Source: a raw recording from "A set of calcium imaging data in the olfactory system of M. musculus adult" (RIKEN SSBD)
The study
In vivo two-photon GCaMP imaging at several stages of the olfactory system (sensory neuron cell bodies, their axon terminals in glomeruli, mitral/tufted cells), comparing activity during nasal airflow and during odors at several dilutions.

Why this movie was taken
It is one trial of many, not chosen for what it shows and possibly uneventful. The stimulus is an increase in nasal airflow (rates unknown); a related trial in the record uses amyl acetate. The field is olfactory bulb glomeruli, with signal inferred to be from mitral/tufted cell dendrites; GCaMP variant and genotype are not given. Artificial sniffing is inferred at one cycle per 0.6 s. Both panels show the same 445 x 24 µm strip (0.66 µm per pixel). Top: gray fluorescence, lightly smoothed. Bottom: dF/F against the mean of 36-41 s, blurred by 4 µm: black no change, red +30%, yellow +80%, white +150% or more, blue -25%, cyan -50%. There are 262 frames, 0.107 s apart, each the mean of 3 scans, covering 36.0-63.9 s of a 70 s recording. Stimulus times were not recorded; onset near 43 s is inferred from other trials in the series, and the end is unknown. Without motion or bleaching correction, tissue movement or bleaching can mimic signal change; detector offset was not subtracted, so percentages are approximate.

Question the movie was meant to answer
Does calcium signal in this strip change when nasal airflow is increased, and if so where, when and in which direction?

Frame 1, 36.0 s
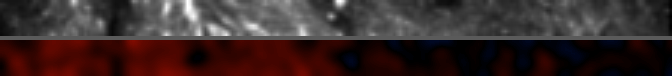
Mitral and tufted cells, the output neurons of the olfactory bulb, probably supply most of the GCaMP signal here through dendrites that branch inside glomeruli. Each glomerulus collects axons from sensory neurons sharing one odorant receptor. Those axons release glutamate onto the dendrites, while periglomerular and short-axon cells restrain both partners. Calcium enters the dendrites through synaptic receptors and voltage-gated channels, so GCaMP reports excitation, slowed by the indicator. In other work, many mouse sensory neurons also respond to air pressure, and airflow alone excited sensory axons in about half of glomeruli (PMC13116878), so airflow can drive glomeruli in the sniff rhythm. This trial asks whether stronger flow raises calcium, or lowers it through inhibition or reduced ongoing input.

The dendrites are still in the baseline period, about 7 s before the inferred onset, but they are not uniformly quiet. The brighter neuropil, with streak-like processes resembling dendrites and dark gaps that may be glomerular borders or vessels, sits modestly above its own 36-41 s mean, by about 8-11%. The dimmer neuropil beyond the second gap stays near its mean, with only patchy, noise-sized deviations. The brighter territories may be catching one artificial-sniff cycle or the tail of spontaneous activity; a single frame cannot exclude drift or bleaching.

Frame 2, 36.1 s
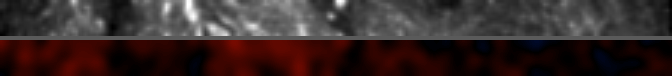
The dendrites on the bright side of the strip are losing part of their raised signal, and unevenly. In the strip between the dark gap and the bright processes, the neuropil falls from roughly 10% above its mean to about 3%, while the streaked territory beyond it and the far-end neuropil across the gap stay 7-9% raised. The dimmer neuropil still hovers within a few percent of its mean.

If this is calcium, it could be the falling phase of a small sniff-locked or spontaneous transient, with input to one group of dendrites ending before that to its neighbours. A drop of some 7 points in 0.1 s is within reach of a fast indicator: in other work GCaMP6f decays with a time of about 150 ms (PMC7378796). The tissue does not slip sideways measurably, which weakens a shift of the nearby sharp edges as the cause, though a focus change is not excluded. The speed argues against bleaching. One step cannot establish a rhythm; recurrence about every 0.6 s would favour sniff-driven input. This is still baseline, so it says nothing yet about increased airflow.

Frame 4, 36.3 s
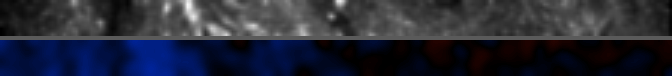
The dendrites on the bright side of the strip finish a fall that spreads across all their territories, while the dimmer neuropil stays near its mean. The neuropil between the dark gap and the bright processes leads, dropping below its mean by 36.2 s and reaching about 12% below by 36.3 s. The streaked territory follows about one frame later, going from about 8% above to 4% below its mean, and the far-end neuropil also ends about 7% below.

Together with the previous step, the decline lasts about 0.3 s, half the inferred sniff cycle, so sensory input to these glomeruli is probably waning between airflow pulses, with timing differing among them. Falling below the mean need not indicate inhibition, because that mean averages peaks and troughs. The bright processes hold their positions, which weakens the sideways-shift explanation, but a small focus change remains possible. The steady dim neuropil argues against a uniform laser or detector fluctuation.

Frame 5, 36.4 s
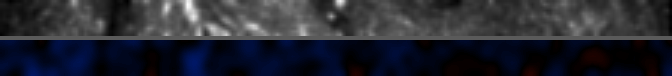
The dendrites next to the dark gap are the first to regain their signal: their neuropil climbs from roughly 12% below its mean to within a percent or so of it in one 0.1 s step. A narrow patch along the brightest processes does not recover, staying perhaps 8% below. The streaked territory and the far-end neuropil remain slightly under their means, and the dim neuropil shifts down by only a percent or two, within its usual flicker.

The territory that led the fall now leads the recovery, as expected if a new airflow pulse reaches its sensory neurons earlier, or drives them more strongly, than those of its neighbours. Renewed glutamate release would then be reloading these dendrites with calcium. The rise, about 11 points in one step, is steeper than any single step of the preceding fall, which lost 7-9 points per step over 0.3 s. A quick rise and slower decline are what calcium entry followed by clearance would give, though a brief focus change stays in play, and one dip is still not a rhythm.

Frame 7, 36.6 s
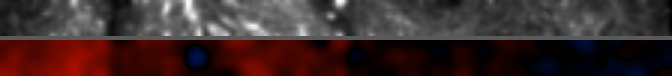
The dendrites on the bright side of the strip are filling with calcium again, probably under a new round of sensory input. The neuropil between the dark gap and the bright processes again goes first, reaching about 9% above its mean by 36.5 s and then easing, while the far-end neuropil keeps climbing from about 4% below its mean to 15% above and the streaked territory reaches about 9%. The dimmer neuropil stays near its mean.

Signal was high at 36.0 s, low near 36.3 s and is high again now, which fits the inferred 0.6 s sniff cycle. The repeated lead suggests that glomeruli receive the pulse at different phases, as known for receptor-specific inputs elsewhere. A round spot on the brightest process remains about 6% low, which could be local inhibition but more likely reflects a slight shift of a sharp structure. In other artificial-sniffing preparations the animal breathes through a tracheotomy that bypasses the nose (PMC6597857), so its own breathing need not share this rhythm; tissue movement caused by each airflow pulse would, so rhythm alone cannot settle the cause.

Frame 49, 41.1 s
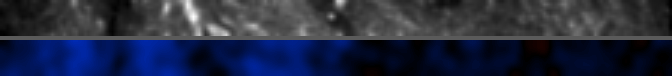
The mitral and tufted dendrites are still cycling as they were 4.5 s ago. Over the intervening cycles they swing 5-10% to either side of their means, most strongly beside the dark gap, and return to a trough after 0.6 s, so the present low signal, about 10-13% below the mean, is a phase of the cycle and not a lasting loss. The cycle average stays within a few percent of its starting level, which argues against substantial bleaching or drift.

The latest cycle is lopsided. The neuropil beside the dark gap jumps by about 15% in 0.1 s, while the streaked territory just past the brightest process stays low and rises a step later; both then sink over about 0.3-0.4 s. Repeated over many cycles, the streaked territory lags by about 65 ms, less than one frame. A quick rise and slower decline fit a burst of glutamate release followed by calcium clearance, although pulse-linked focus shifts can also be lopsided. The abrupt timing border is probably a glomerular boundary. The dim neuropil stays within a few percent of its mean, with a faint late rise nearest the bright side. No airflow response is visible yet, as expected before about 43 s.

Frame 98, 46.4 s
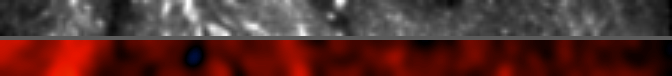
The mitral and tufted dendrites have gone through an abrupt, strong excitation and are now settling to a smaller sustained response, as expected if stronger airflow raised their sensory input at about 43.1 s. Within three frames the far-end neuropil climbed to about 55% above its mean, and the neuropil beside the dark gap and the streaked territory to about 30%; a second pulse peaked near 43.9 s. Over the next 2-3 s this onset response shrank by more than half. Now troughs lie near the baseline mean and peaks reach about 25% in the far end and beside the gap and 18% in the streaked territory. The swings are only about a fifth to two fifths larger than at baseline, so much of what remains is a raised floor. Probably glutamate release is stronger or longer and calcium is incompletely cleared between pulses, while sensory adaptation or feedback inhibition trims the first surge.

The dim neuropil responded too. It rose by 15-20% in patches, starting 0.1-0.2 s later and peaking as the brighter dendrites were dipping, so it is not simply scattered light, and it has since fallen to 6-8%. Bleaching or slow focus drift cannot explain so sudden a rise. The neuropil beside the gap still leads, and the spot on the brightest process stays low relative to its neighbours through the cycle, favouring slight displacement over phasic inhibition.

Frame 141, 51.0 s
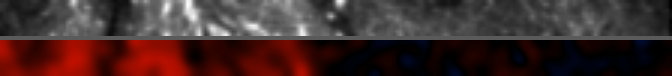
The mitral and tufted dendrites on the bright side are holding a modest response that is fading only slowly, while the dim neuropil has lost most of its own. Averaged over a cycle, calcium beside the dark gap is still 8-9% above its mean, against about 11% at 46.4 s, the far end stays near 12% and the streaked territory near 6%. Peaks reach about 20-25% at the far end and beside the gap and 15% in the streaked territory, with troughs 2-6% below the mean in the latter two and just above it at the far end. The dim neuropil has fallen from 6-8% to within 1-2% of its mean.

Airflow pulses probably still drive these glomeruli more strongly than at baseline, with the gain reduced by sensory adaptation or by GABAergic and dopaminergic restraint of axon terminals. In other work, habituation of glomerular odor responses arose mainly in the sensory neurons (PMC4585128). The loss differs in pace between territories, so one shared cause such as bleaching is unlikely to explain all of it. The neuropil beside the gap still leads by about 60 ms, so the phase order survives the fading.

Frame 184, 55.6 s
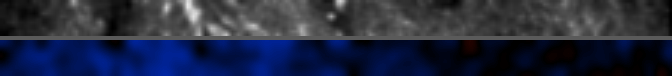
The mitral and tufted dendrites kept their raised calcium until about 55.2 s and have now abruptly begun to lose it. Through 54.7 s the far end peaked near 20% above its mean and returned only to about zero between pulses, and the neuropil beside the dark gap still peaked at 20-22%. The pulse at 55.1-55.2 s reached only about 13% in both, and in the present trough the far end lies 9% below its mean, the neuropil beside the gap 13% and the streaked territory 9%, deeper than in any earlier trough of the elevated period. A change within one cycle and across all bright territories, after a nearly steady plateau, fits an end to the stronger airflow better than adaptation, which should be gradual.

The neuropil beside the dark gap still rises before the streaked territory, so sensory input arrives with each pulse. The dim neuropil nearest the bright side has slipped from its mean to 3-4% below it in this last trough. The spot on the brightest process stays close to its mean, with no clear shift. One low trough cannot show whether the dendrites are returning to their baseline cycle or going below it.

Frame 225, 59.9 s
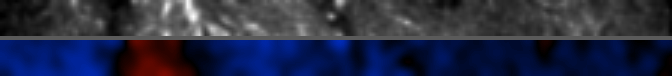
The mitral and tufted dendrites first fell together and have since split by territory. By 56.2 s troughs reached 17-18% below the mean in all three bright territories, including the neuropil beside the dark gap, whose peaks stayed within 5% of the mean until about 57.7 s. Its peaks have since climbed back to 9-10% above, so it is regaining its baseline cycle. The far-end and streaked territories have not recovered: they peak 5-9% below their means and dip to 16-18% below. Their swing of roughly 10-13% is only slightly smaller than at baseline, so each pulse still excites them, and what they have lost is mainly their calcium floor.

Adapted sensory neurons that release less glutamate at rest, or lingering inhibition of their terminals and of the dendrites after the strong drive, could lower the floor and spare the pulses, with the spared territory recovering faster. The dim neuropil lies about 5% low, yet one thin process within it now stands out, so loss is not uniform there. Bleaching would not reverse beside the gap while persisting on either side. Sideways slippage is negligible; local tilt or focus change remains possible, and the brightest process dimmed by about 15% around 57-58 s and recovered, not in step with the pulses.

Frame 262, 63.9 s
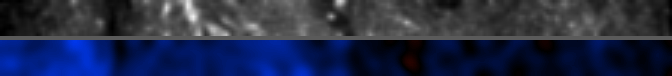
The mitral and tufted dendrites have held their split for 4 s. The neuropil beside the dark gap has completed its recovery, swinging from about 12% below its mean to 11-12% above as at baseline. The streaked territory starts rising later, from about 16% below to 5% below, and the far end moves between about 16% and 4-8% below. Both keep most of their baseline swing but have lost their calcium floor, the reverse of 46.4 s. Tonic inhibition or reduced ongoing input could lower it while leaving pulsed input intact; local defocus or tilt remains possible.

Over the trial, calcium rose abruptly at about 43.1 s, most at the far end, shrank within 2-3 s to a slowly fading plateau, and fell in about one cycle near 55.3 s, some 12 s after the rise. It then stayed about 10% below baseline at the far end and in the streaked territory, dipped briefly and recovered beside the gap, and ended a few percent low in the dim neuropil. The early shrinkage is probably adaptation or feedback inhibition, and the sharp late fall probably airflow offset; without recorded stimulus times that assignment stays an inference.

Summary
Olfactory sensory axons release glutamate in glomeruli onto mitral and tufted dendrites, which probably supply most of this GCaMP signal; local interneurons restrain both. From 36.0 to 43 s, the brighter territories cycled every 0.60 s, 5-10% either side of their means, as expected if each airflow pulse drives input. The neuropil beside the dark gap led the streaked territory by about 65 ms.

At about 43.1 s calcium jumped within three frames, to about 57% above the mean at the far end (nearly 70% in its most active part), 34% beside the gap, 29% in the streaked territory and, slightly later, 15-20% in the dim neuropil. It shrank over 2-3 s to a slowly fading plateau with enlarged pulses riding on it. Near 55.3 s all bright territories fell within about one cycle. The far-end and streaked territories then stayed about 10% below baseline to the end. The neuropil beside the gap dipped about 7% and recovered over some 5 s, and the dim neuropil ended 3-4% low. Pulses continued throughout.

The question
Yes, calcium changed, and probably because of the airflow. It rose everywhere in the strip at 43.1-43.3 s, most at the far end, too abruptly for bleaching or slow drift and without measurable sideways tissue movement, although airflow-evoked focus change is not excluded. It fell at about 55.3 s. In the related amyl acetate trial of the same strip, a different territory, the dim neuropil, responded first, at 43.4 s, and fell at about 55.6 s, so a shared stimulus of roughly 12 s is likely. The early shrinkage inside that window therefore suggests adaptation or feedback inhibition, and the late fall airflow offset. In rats, flow of odorless air altered the activity of about a quarter of mitral/tufted cells (PMC3027679). One trial without stimulus times, focus control or a no-step control cannot prove cause.

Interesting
1. The far-end and streaked dendrites sat about 10% below baseline for 8 s after offset while keeping most of their pulses. In the odor trial the streaked territory, strongly driven there, fell nearly 20% below, while the far end stayed near its baseline at first and slipped only about 5% late. Suppression may thus follow strong drive, through adapted sensory neurons or lasting inhibition. Confidence is moderate, since local defocus remains possible. Repeat trials with a calcium-insensitive red marker, blocking GABA-B and D2 receptors.

2. Every territory had a large onset followed by a smaller response, and the dim neuropil faded almost completely. Sensory adaptation or presynaptic inhibition could make these dendrites report mainly flow changes. Confidence is high for the shape, low for the mechanism. Vary step size and duration, and image sensory axon terminals alongside the dendrites.

3. The neuropil beside the gap led the streaked territory by 65-70 ms before, during and after the elevation, though its lead over the far end varied from 30 to 60 ms. Its glomerulus may receive earlier input through its receptor type or epithelial position. Confidence is fairly high for the order, low for the cause, because pulse-linked movement could contribute. Image faster, record airflow and breathing, and vary the pulse rate.

